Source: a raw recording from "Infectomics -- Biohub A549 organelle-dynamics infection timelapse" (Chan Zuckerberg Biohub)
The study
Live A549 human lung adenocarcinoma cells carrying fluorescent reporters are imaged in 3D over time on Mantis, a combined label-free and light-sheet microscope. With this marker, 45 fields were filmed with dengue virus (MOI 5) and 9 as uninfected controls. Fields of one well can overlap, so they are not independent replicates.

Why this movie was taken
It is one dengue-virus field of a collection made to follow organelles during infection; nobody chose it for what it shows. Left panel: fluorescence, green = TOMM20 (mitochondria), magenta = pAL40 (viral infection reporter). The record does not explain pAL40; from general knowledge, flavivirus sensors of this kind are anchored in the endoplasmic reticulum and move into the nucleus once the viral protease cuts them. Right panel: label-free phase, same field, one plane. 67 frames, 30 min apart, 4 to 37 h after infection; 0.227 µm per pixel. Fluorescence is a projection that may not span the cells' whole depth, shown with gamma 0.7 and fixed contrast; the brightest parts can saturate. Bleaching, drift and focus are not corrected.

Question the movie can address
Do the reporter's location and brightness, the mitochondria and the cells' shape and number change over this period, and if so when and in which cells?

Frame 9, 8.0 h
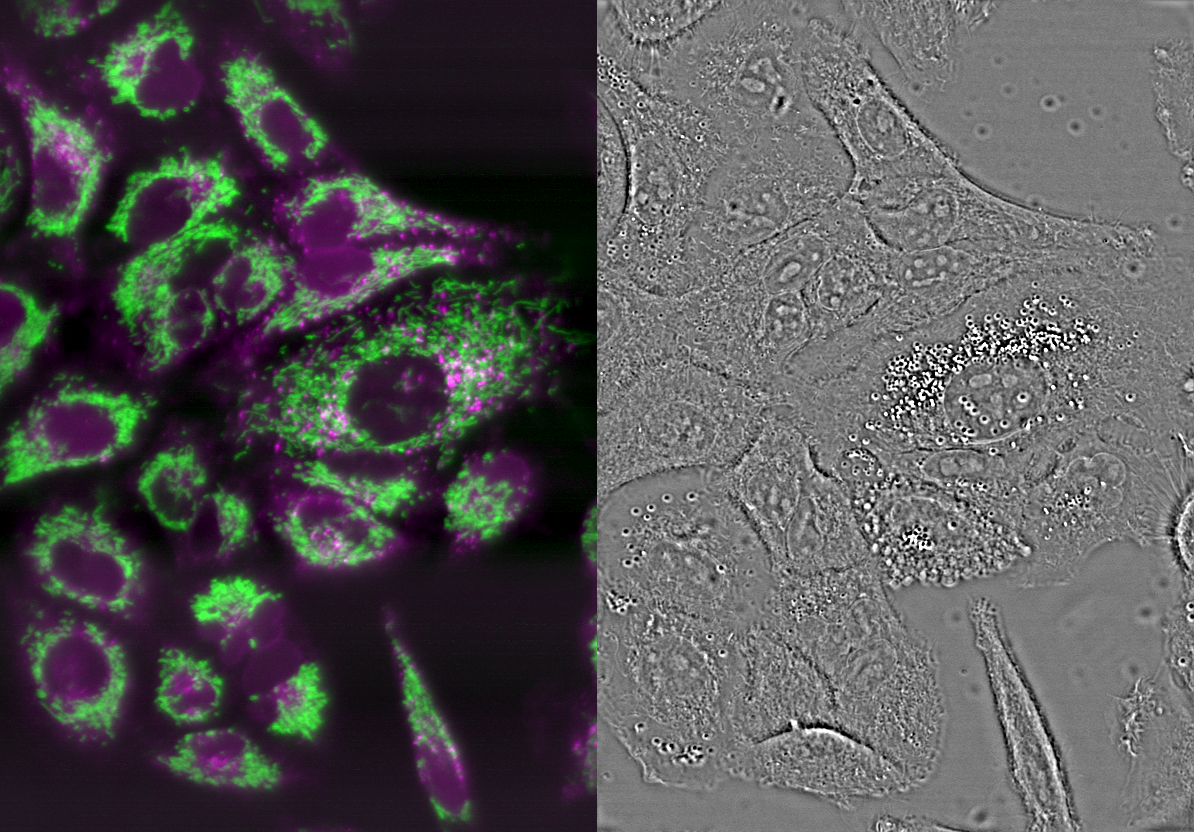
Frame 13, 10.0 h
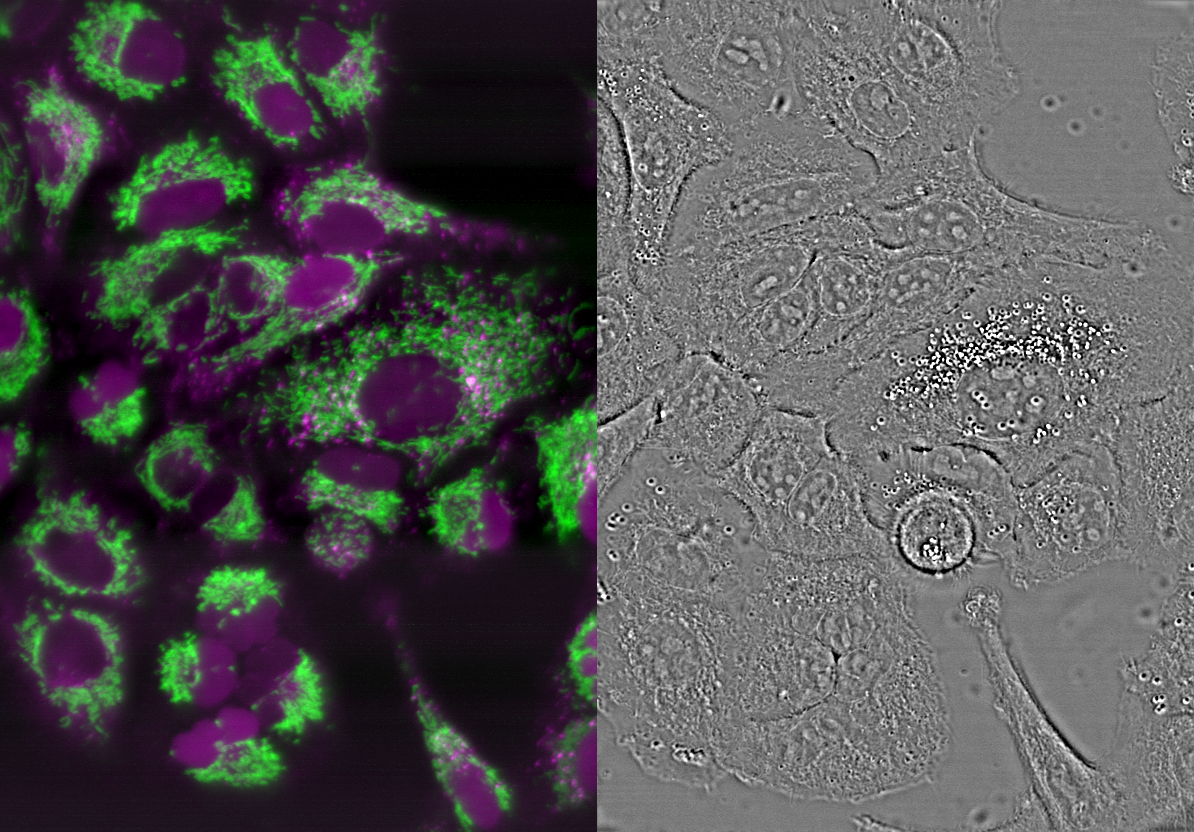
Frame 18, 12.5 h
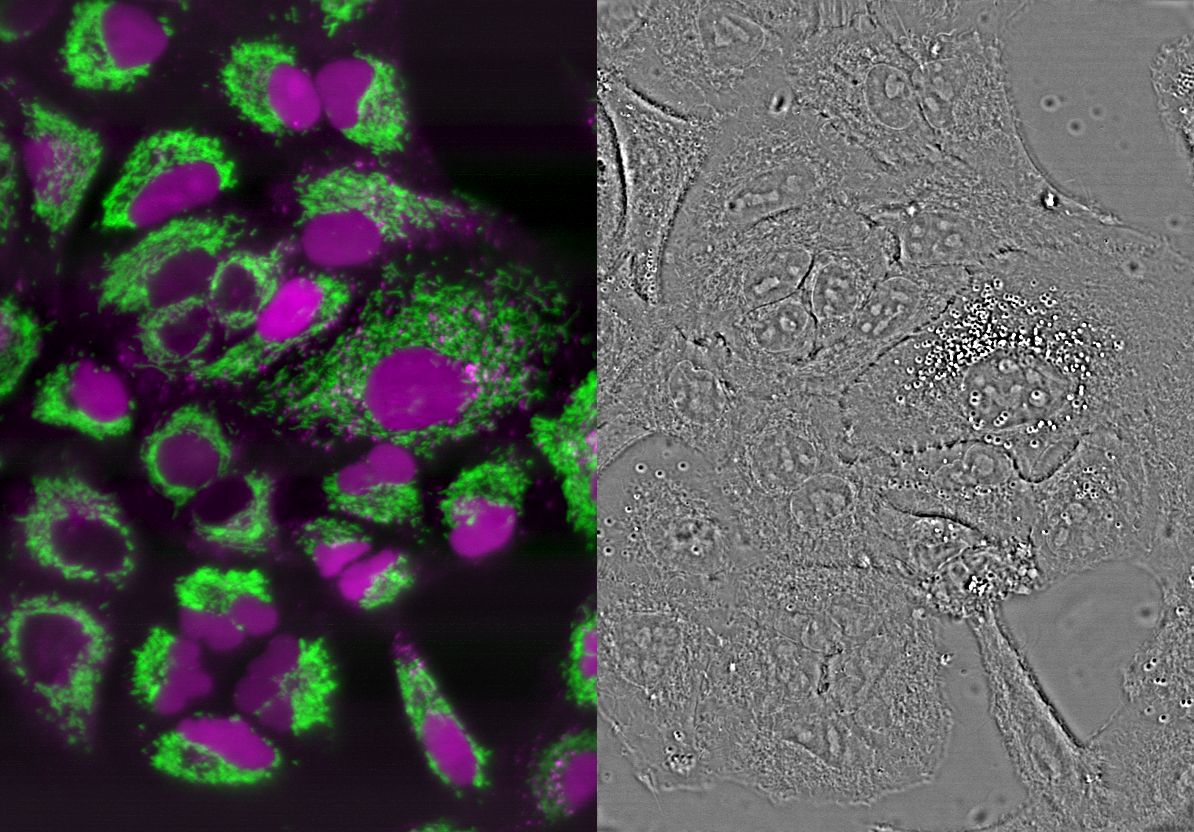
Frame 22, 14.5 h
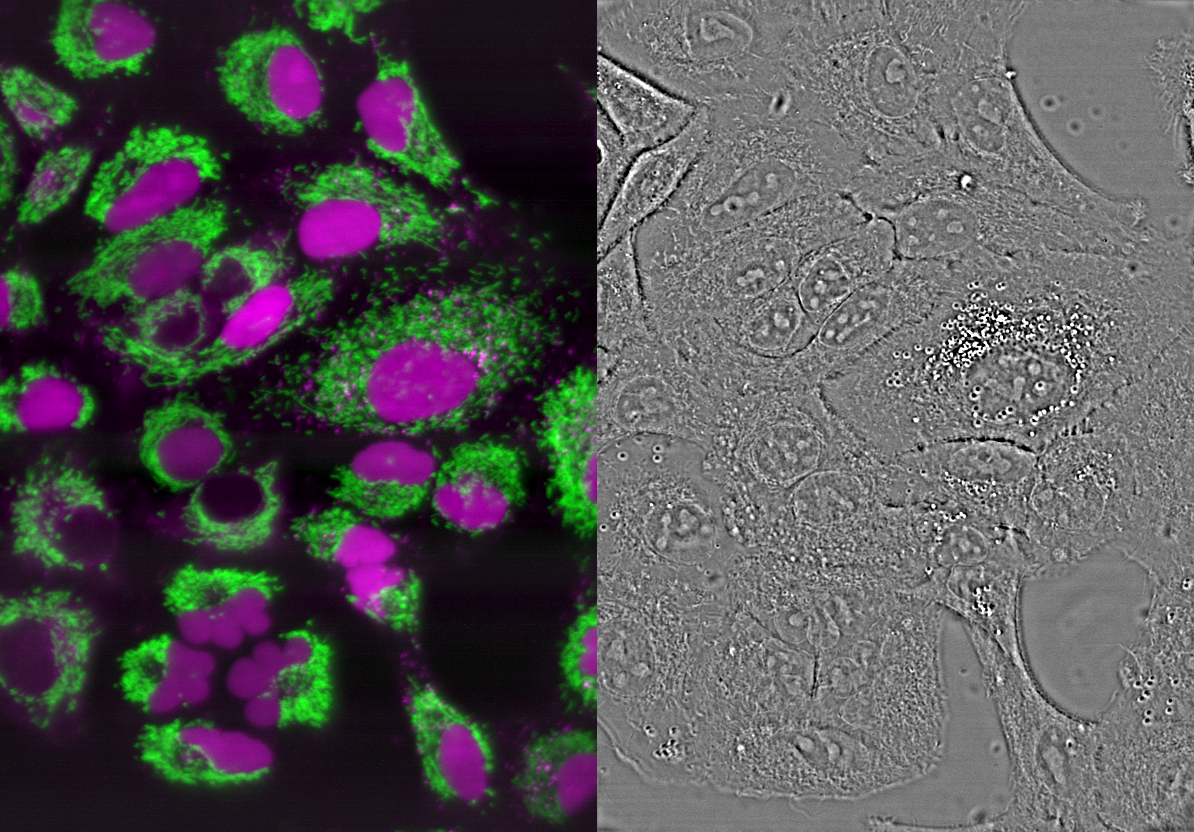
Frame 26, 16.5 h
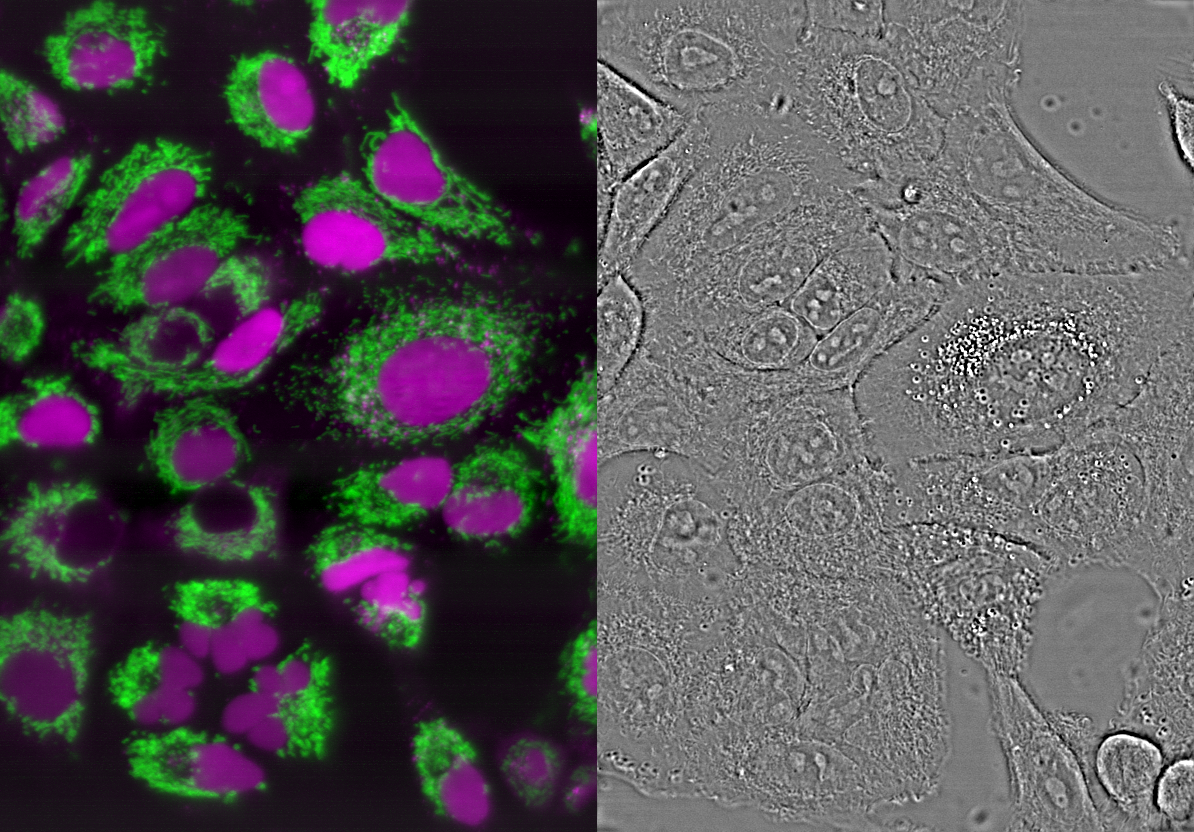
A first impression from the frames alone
A lineage keeps the reporter out of its nuclei for over 30 h among strongly positive neighbours. Frames: the sisters born at 5.5 h keep dark nuclei while touching intensely positive cells, then divide at about 35.5 and 36.5 h into dim daughters. A lower-left cell likewise gives dim daughters at about 24 h. Neighbours turn positive at widely different times, yet these never switch, even with positive cells beside them for long enough that secondary infection might be expected. Inference: the lineage may have escaped infection, may be in an antiviral state, may be infected with little protease, or may lack cleavable reporter.

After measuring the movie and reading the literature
A few cell families stay infection-negative among infected neighbours
In one dengue-treated field, 2 of about 22 starting cells gave families (6 cells at the end) whose infection sensor never visibly entered the nucleus up to 37 hours, although most neighbours switched; whether they escaped infection, were protected, or could not report it was not tested.

Two things this claim needs could not be tested: whether the dark cells contain virus (no stain) and whether sisters agree more than unrelated neighbours (only two dark founders, with uncertain early pedigrees). What follows is about where the reporter is.

In this field, 2 of about 22 starting cells gave families whose nuclei were still dark at 37 h, 6 cells against about 28 positive. The first family is clear. A flat cell rounds up at 5.0 h and has become two at 5.5 h. Both daughters stay dark for about 30 h beside a cell whose nucleus rises from 0.30 to 0.83, then divide near 35.5 and 36-36.5 h into four dark cells, seen for 1.5 h or less. The second, at lower left, divides at 24 h into two dark daughters. The observation is correct.

These cells are not blank. Reporter lies outside the nucleus, and nucleus-to-cytoplasm ratios are mostly 0.36-0.85, like the uninfected control; switched cells pass 1.4 and reach 9. A neighbour with equally faint reporter switched visibly near 12 h. Moving the measuring disc barely changes D1 and D2, except at frame 52, where it touches the bright neighbour. Against this, several hand measurements exceed 1, including some in the control, and reporter dims late. The projection may not span the cell, so exact ratios are unreliable, but it cannot easily make selected nuclei dark among bright ones.

No productive infection is the simplest reading (about 0.70). An uncleavable reporter or very little protease remains possible.

Similar dark cells with cytoplasmic reporter were seen at 37 h in B3 (about 5) and A4 (about 4), not in A3 or B2; one was tracked. A4, B2 and the control also hold reporter-poor cells, which must be left out of any count.

The lineage interpretation is weak. The mother divided within hours of the inoculum, so her descendants are one independent event, and agreement needs no inherited resistance. The second family's early neighbour, possibly a sister, switched. Nor is missing secondary infection decisive: another lower-left cell became positive only at 33-37 h. Interferon protection is plausible but unmeasured.

The nearest paper opened, PMC5850402, already scores reporter-negative A549 cells in live Zika cultures; heritable susceptibility in A549 is known for adenovirus (PMC11542551). What is left is a small dengue example with division history. The record reports no result. A decisive test would stain tracked cells for NS3, viral RNA and an interferon-induced protein, and compare many sister pairs with neighbours.

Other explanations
1. Antiviral (interferon-type) protection, about 0.3 as a contributor, overlapping the main reading. For: dengue induces IFITs in A549 (PMC3817122, abstract only); no uninfected cells were recovered late in Huh7 (PMC5826272). Against: untested; one large cell converted at about 33 h.
2. Heritable resistance of the lineage, about 0.08. For: heritable adenovirus susceptibility in A549 (PMC11542551). Against: n = 2 founders; sister agreement is expected from one uninfected mother; P3, possibly D3's sister, switched.
3. Reporter defect: loss of expression about 0.05 for these 6 cells (cytoplasmic signal is present), uncleavable reporter about 0.05 (cannot be excluded). Reporter-poor cells are real elsewhere: cytoplasm 0.028-0.030 in two A4 cells and one B2 cell, 0.023 in another A4 cell whose signal is at background, and green-only cells in the control.
4. Infected with little protease, or abortive, about 0.15. Untested.
5. Projection, focus or bleaching artefact, under 0.05: neighbours in the same frames are bright and N/C is internal, but the projection may not span the whole depth, so out-of-plane light makes exact N/C unreliable.

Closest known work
NEAREST OPENED: PMC5850402 (passages): Zika protease reporter live in A549; cells with no nuclear GFP in infected cultures are scored as uninfected and mostly survive. Same: reporter-negative A549 among positives. Different: dengue here, and division pedigrees followed; the passages read have no lineage tracking. Left as new: only a two-family dengue example.
PMC9640912 (opened, passages): FlavER ER-anchored reporter, U2OS, dengue MOI 10; nuclear entry from about 8 h, none in mock. Passages read do not follow negative lineages.
PMC5826272 (opened, passages): single-cell dengue/Zika RNA in Huh7; extreme heterogeneity, no uninfected cells recovered late. Here some reporter-negative A549 remain at 37 h.
PMC11542551 (opened, passages): A549 clones keep adenovirus susceptibility at least 9 weeks; different virus, population assay.
PMC3817122 (abstract only): dengue induces IFITs in A549.
PMC9682998 (abstract only): RSV-induced interferon protects A549 against influenza.

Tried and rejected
Automatic tracking slipped off cells; positions were set by eye and checked with 9 shifts in D1/D2 only. Absent reporter as the reason for these cells was rejected. A red threshold alone is not a valid infection count: it marks cytoplasm in the control (8 blobs) and in A4 dark cells. Whole-cell red in mitosis (mother 0.098, other discs 0.103-0.121) was too crude to interpret. Not run: sister-versus-neighbour statistics, remaining control fields.

